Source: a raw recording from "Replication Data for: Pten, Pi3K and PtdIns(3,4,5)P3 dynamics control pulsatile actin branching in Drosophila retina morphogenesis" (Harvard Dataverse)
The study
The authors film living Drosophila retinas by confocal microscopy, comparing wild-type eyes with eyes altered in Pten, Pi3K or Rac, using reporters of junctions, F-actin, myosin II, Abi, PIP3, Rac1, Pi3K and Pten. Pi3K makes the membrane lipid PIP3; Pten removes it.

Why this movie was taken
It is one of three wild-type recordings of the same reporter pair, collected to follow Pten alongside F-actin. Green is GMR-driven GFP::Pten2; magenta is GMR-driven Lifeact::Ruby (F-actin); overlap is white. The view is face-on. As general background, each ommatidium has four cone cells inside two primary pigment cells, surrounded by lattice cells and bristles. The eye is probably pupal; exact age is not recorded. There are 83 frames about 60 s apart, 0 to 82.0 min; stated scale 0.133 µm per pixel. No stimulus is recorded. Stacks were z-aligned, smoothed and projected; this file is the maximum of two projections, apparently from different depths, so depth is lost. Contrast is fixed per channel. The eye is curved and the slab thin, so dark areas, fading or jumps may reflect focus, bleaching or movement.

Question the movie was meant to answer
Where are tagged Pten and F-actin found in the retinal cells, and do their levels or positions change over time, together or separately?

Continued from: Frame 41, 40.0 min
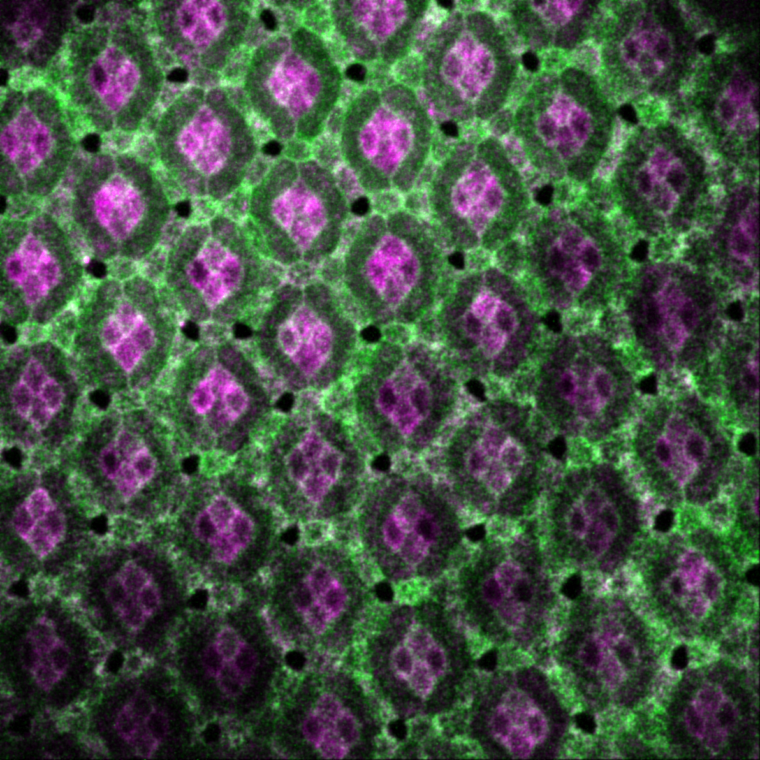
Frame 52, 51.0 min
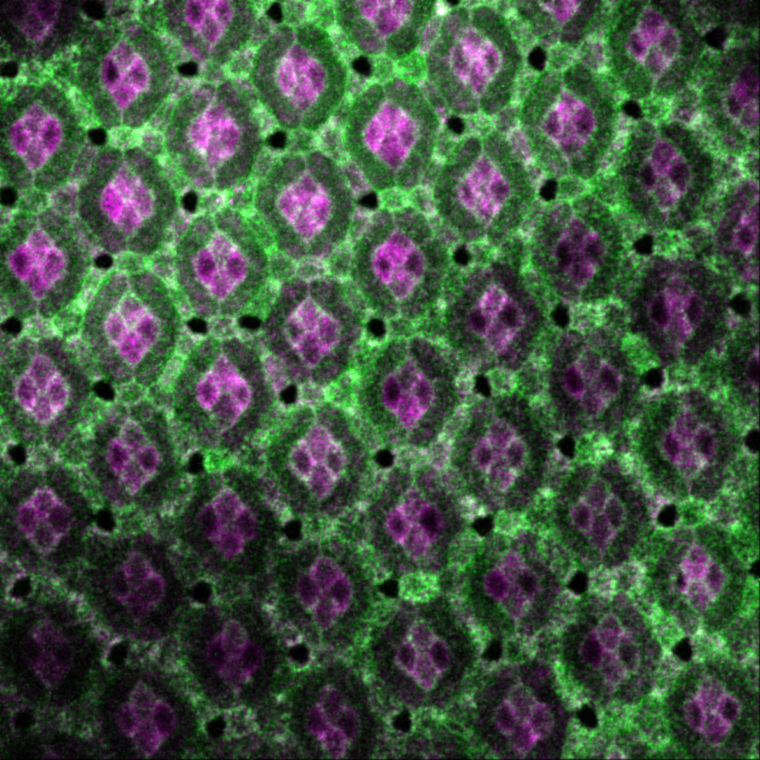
The ommatidia keep fluctuating separately within a fixed lattice, and the new cases again suggest small height changes. One ommatidium dims at 44 min, partly recovers at 46, is dim again at 47–49 and regains some cone-cell outlines by 51. Another, farther along the lattice, loses more than half its cone-cell Lifeact between 42 and 47 min and recovers most of it by 51. Such reversals argue against bleaching as their cause. Beside the paired bristles, one unit's cone-cell mesh thins and its primary cells darken by 49–51 min, while a neighbour's primary cells lighten in both markers. Contractile shape changes could tilt units against each other, though local actin changes remain possible.

The actin-rich foci at bristle contacts turn over separately: the paired-bristle spot is indistinct by 42 min and the one at the other bristle by 44, while a broad patch rich in both markers beside a third bristle tightens into a compact focus by 51. Several Pten-rich lattice cells stay so. Under the fluctuations, the slow separation of the markers continues: on the brighter side Lifeact slips by about 5% in cone and lattice cells while GFP::Pten rises slightly, which bleaching of the red tag could help explain.

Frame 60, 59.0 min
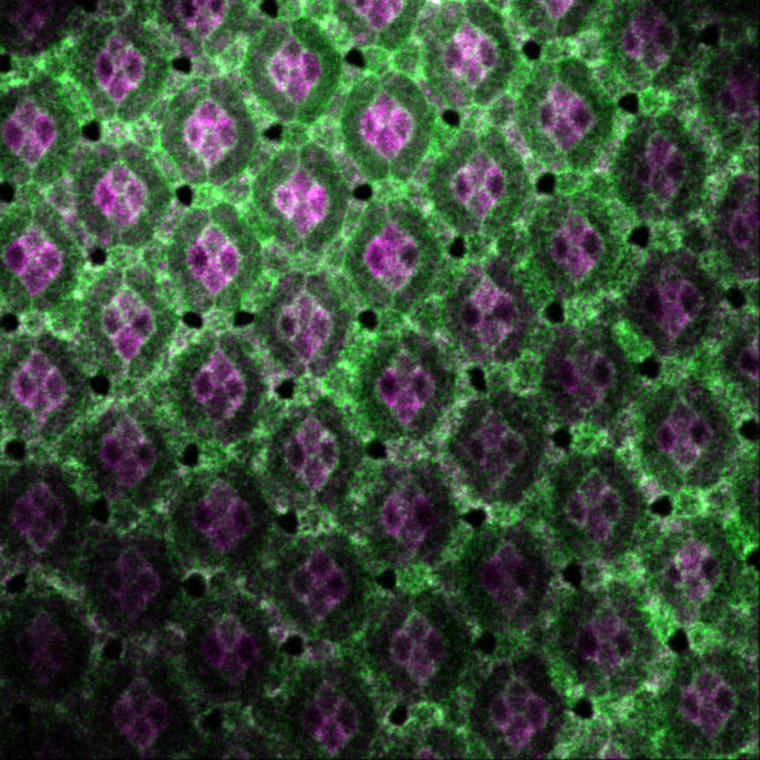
The ommatidia continue to fluctuate within a fixed lattice, but several now dim more lastingly toward the dimmer side. One unit's cone cells lose Lifeact and its primary cells darken by 56 min, with little recovery by 59. A neighbour keeps its four-cell outlines until 58 and then fades within a minute, while lattice cells around it stay bright in both markers. Either this unit sinks relative to the lattice, or its cone cells lose cortical actin; a projection cannot decide. Farther along, another ommatidium gains clearer cone-cell contacts, and units on the brighter side stay bright, so uniform bleaching cannot explain the pattern.

The compact focus beside the third bristle stays rich in both markers to about 54 min, and the drifting tissue then carries it to the margin of the view, so its later fate is unknown. An elongated lattice cell stays Pten-rich, and a patch beside another bristle stays relatively Lifeact-rich and Pten-poor, again favouring uneven expression. No Pten change is seen to precede an actin change at this one-minute sampling.

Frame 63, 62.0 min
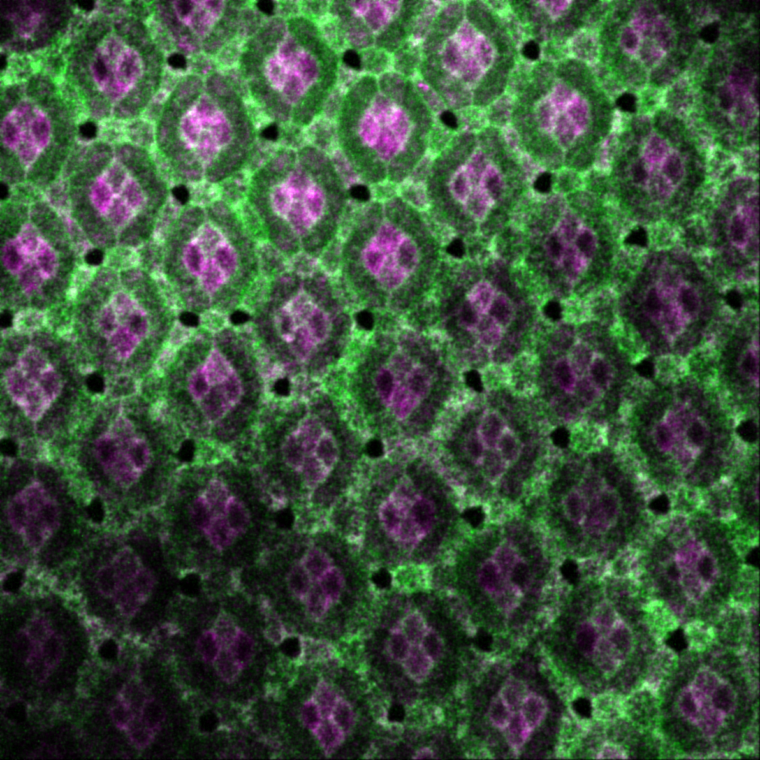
Neighbouring ommatidia trade places in the slab, moving in opposite directions within three minutes. The unit that had faded by 59 min stays dim through 60, begins to regain cone-cell contacts at 61 and shows a clear four-cell outline by 62, as its primary cells lighten. Just beyond a shared bristle, another unit starts with visible cone-cell contacts, then dims by 60–61 as its primary cells darken, and stays dim. A third, adjoining unit sharpens from 61 min.

The first recovery shows that not all the dimming I called more lasting at 59 min was so. Opposite changes across a fixed lattice fit small height shifts, perhaps as contractility in one unit pushes or tilts its neighbours, but local cortical actin pulses remain possible.

In the third unit, one flanking cone cell remains fuller of Lifeact than its partner even as the outlines sharpen, perhaps from unequal expression. Lattice cells remain Pten-rich, and Pten shows no consistent lead over actin.

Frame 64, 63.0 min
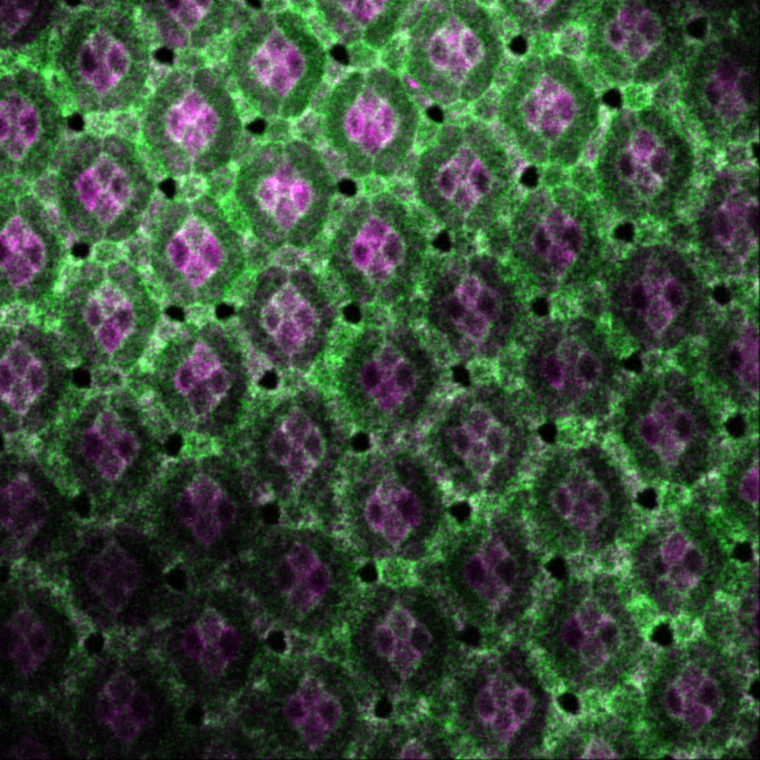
The retina mainly slides sideways as a sheet over this minute: bristles and ommatidia move together and no cells exchange neighbours. Lifeact and GFP::Pten also weaken together in several units toward the dimmer side, where some primary cells darken. Because the sheet is curved, a lateral slide probably also changes the depth sampled in each ommatidium, so this is weak evidence for protein loss.

Within cone-cell groups, Lifeact changes are uneven. In one brighter unit, one flanking cone cell remains intensely labelled while its partner and a polar cell look less filled. Beside the paired bristles, a small Lifeact-rich spot in a cone cell is no longer distinct. Local actin turnover or slight tilting could explain either, and one minute cannot separate them from flicker.

A short Lifeact-rich, Pten-poor streak near another bristle travels with its lattice cell, so it is a structure in the tissue. Lattice cells remain Pten-rich, with no sign that Pten leads actin.

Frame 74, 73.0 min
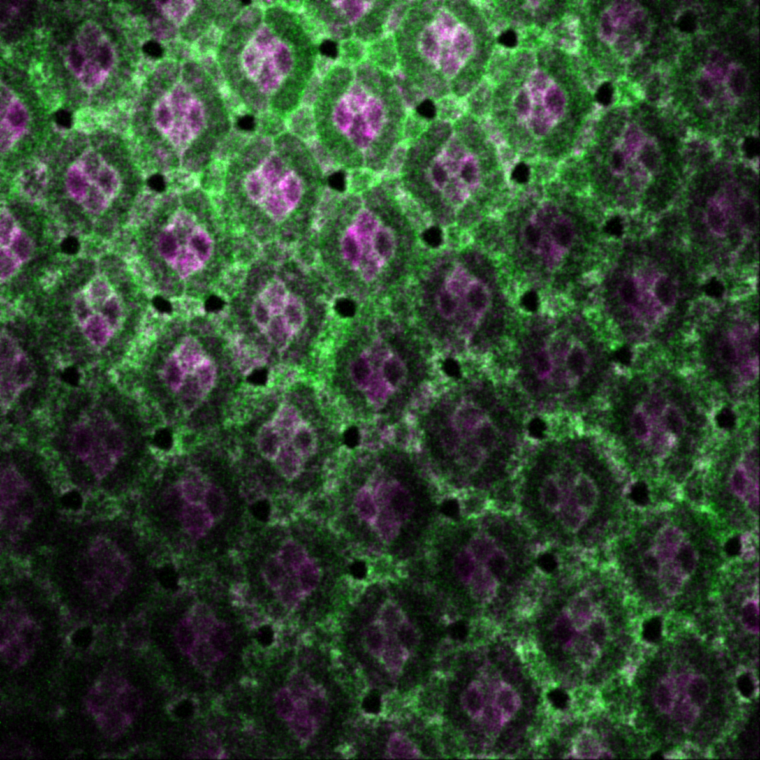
The cone cells on the brighter side lose their dense Lifeact mesh, or are sampled at a level where it is thinner, while their contacts stay labelled. Several units that were filled at 63 min show four-cell outlines with darker flanking cells by 73 min. One beside the paired bristles opens by 66 min, and its neighbour mostly after 68 min. Across these units the flanking cells lose about a quarter of their Lifeact, the cone-cell contacts about an eighth and the surrounding lattice cells about 5%, with primary–lattice rims still GFP::Pten-bright. Uniform bleaching would not spare the lattice in this way. The same sequence, flanking cells first and contacts less, appeared at 8 and 23 min when the retina shifted through the slab, so a slower depth change is the likeliest cause; net loss of cone-cell cortical actin remains possible.

Elsewhere, units move in opposite directions. One gains bright cone-cell contacts by 68 min and mostly keeps them, while the next along the lattice dims and another loses its outlines by 73. A unit beside the paired bristles dims abruptly at 65 and recovers by 68.

The unusually intense flanking cone cell loses much of its excess, so expression differences alone cannot explain it. Neighbours are unchanged, and Pten shows no lead.

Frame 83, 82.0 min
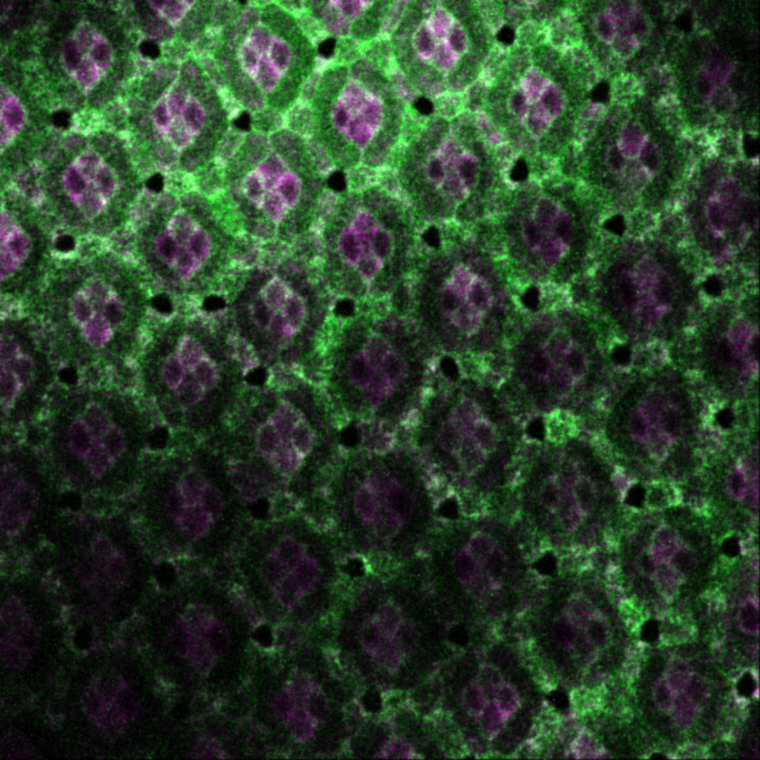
The retina is probably still slipping through the slab as the recording ends: the well-lit cap of the eye contracts toward its crown, and cone cells there lose still more of their fill while contacts and lattice weaken less. Beside the paired bristles, both primary cells of one ommatidium lose GFP::Pten and Lifeact by 76–78 min and stay dark. Their cone cells dim by about a third at the same time and then regain clear contacts by 79–82, but only about a third of the lost signal. Tilt or a reshaped primary-cell surface could separate the two cell types in this way, as could local loss of cortical actin and membrane.

Elsewhere, ommatidia still dim and recover within minutes. A small lattice cell beside another bristle, Pten-rich since the start, fades around 74–76 min and is back to its earlier level by 78–80, so its brightening is a recovery of a standing expression difference, not new accumulation. One polar cone cell stays Lifeact-rich throughout, favouring uneven expression there.

Over 82 minutes the cells keep their neighbours. Pten stays most prominent in lattice cells and actin over cone cells. When they fluctuate they do so within the same minute, with no lead of either, but over the whole recording GFP::Pten rises relative to Lifeact in all three cell types.

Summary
The pupal-looking retina keeps a finished honeycomb: primary cells enclose four cone cells, lattice cells join the units, ommatidia stay about 14.4 µm apart, and no cells visibly exchange neighbours over 82 min. Within it, Lifeact is strongest over cone cells, while GFP::Pten is most prominent in lattice cells and at primary–lattice rims. Both markers dim together at 8 min and again at 23, each time toward every margin while the crown of the eye is spared, as when a domed tissue shifts through a thin slab; each drop is followed by slow recovery. From 23 min onward, individual ommatidia brighten and dim out of step, sometimes in opposite directions (59–62 min). Small height changes, perhaps driven by contractility, explain this best, but actin pulses remain possible. Lifeact-rich foci beside bristles last several minutes to about 15, and puncta in lattice cells come and go faster. From 63 to 82 min, cone cells on the brighter side lose Lifeact fill more than contacts as the well-lit cap shrinks, probably another depth change.

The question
Location is clear at 0 min and holds at 82: tagged Pten favours lattice cells and rims, F-actin favours cone cells, and they overlap at contacts. In fixed pupal eyes, F-actin is likewise mostly apical and junctional, with more at cone–cone contacts than at cone–primary contacts (PMC5443664). On the scale of minutes the two markers change together, within the same minute, in cone, primary and lattice cells; shared focus can account for much of this, and a lead shorter than a minute would be missed. Over the whole movie they separate: on the brighter side Lifeact falls by nearly half in cone cells and a quarter in lattice cells, while GFP::Pten rises by about 15% in lattice cells and 40% in primary cells. The two other wild-type recordings show the same shift in ratio. Unequal bleaching or continued transgene accumulation could explain it, so it is not evidence that Pten removes actin. Pten-poor Lifeact puncta (15–22 min) are a local separation. Causation is untested.

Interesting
First, neighbouring ommatidia fluctuate almost independently, clearest at 59–62 min. Each unit may move or contract semi-autonomously. I am confident of the fluctuations, but only moderately of height change. Unprojected stacks with a membrane marker would separate height from actin level; myosin inhibition would test contractility.

Second, the flanking cone cells, probably anterior and posterior, often have darker interiors than the polar pair. They darken abruptly when the tissue shifts at 8 and 23 min and refill afterward, so sampled depth accounts for much of the effect; their actin mesh probably lies at a different level from the contacts. The pattern is fairly secure, and which level is deeper is only inferred. Depth-resolved phalloidin staining at several ages, with an apical marker, could settle this.

Third, Lifeact puncta without matching GFP::Pten recur in lattice cells, including one probable tertiary cell (15–22 min). They could be local actin assemblies or acidic organelles that quench GFP. I cannot choose between them. Faster imaging with Rab7 or LysoTracker, an independent actin probe and endogenously tagged Pten would test this.

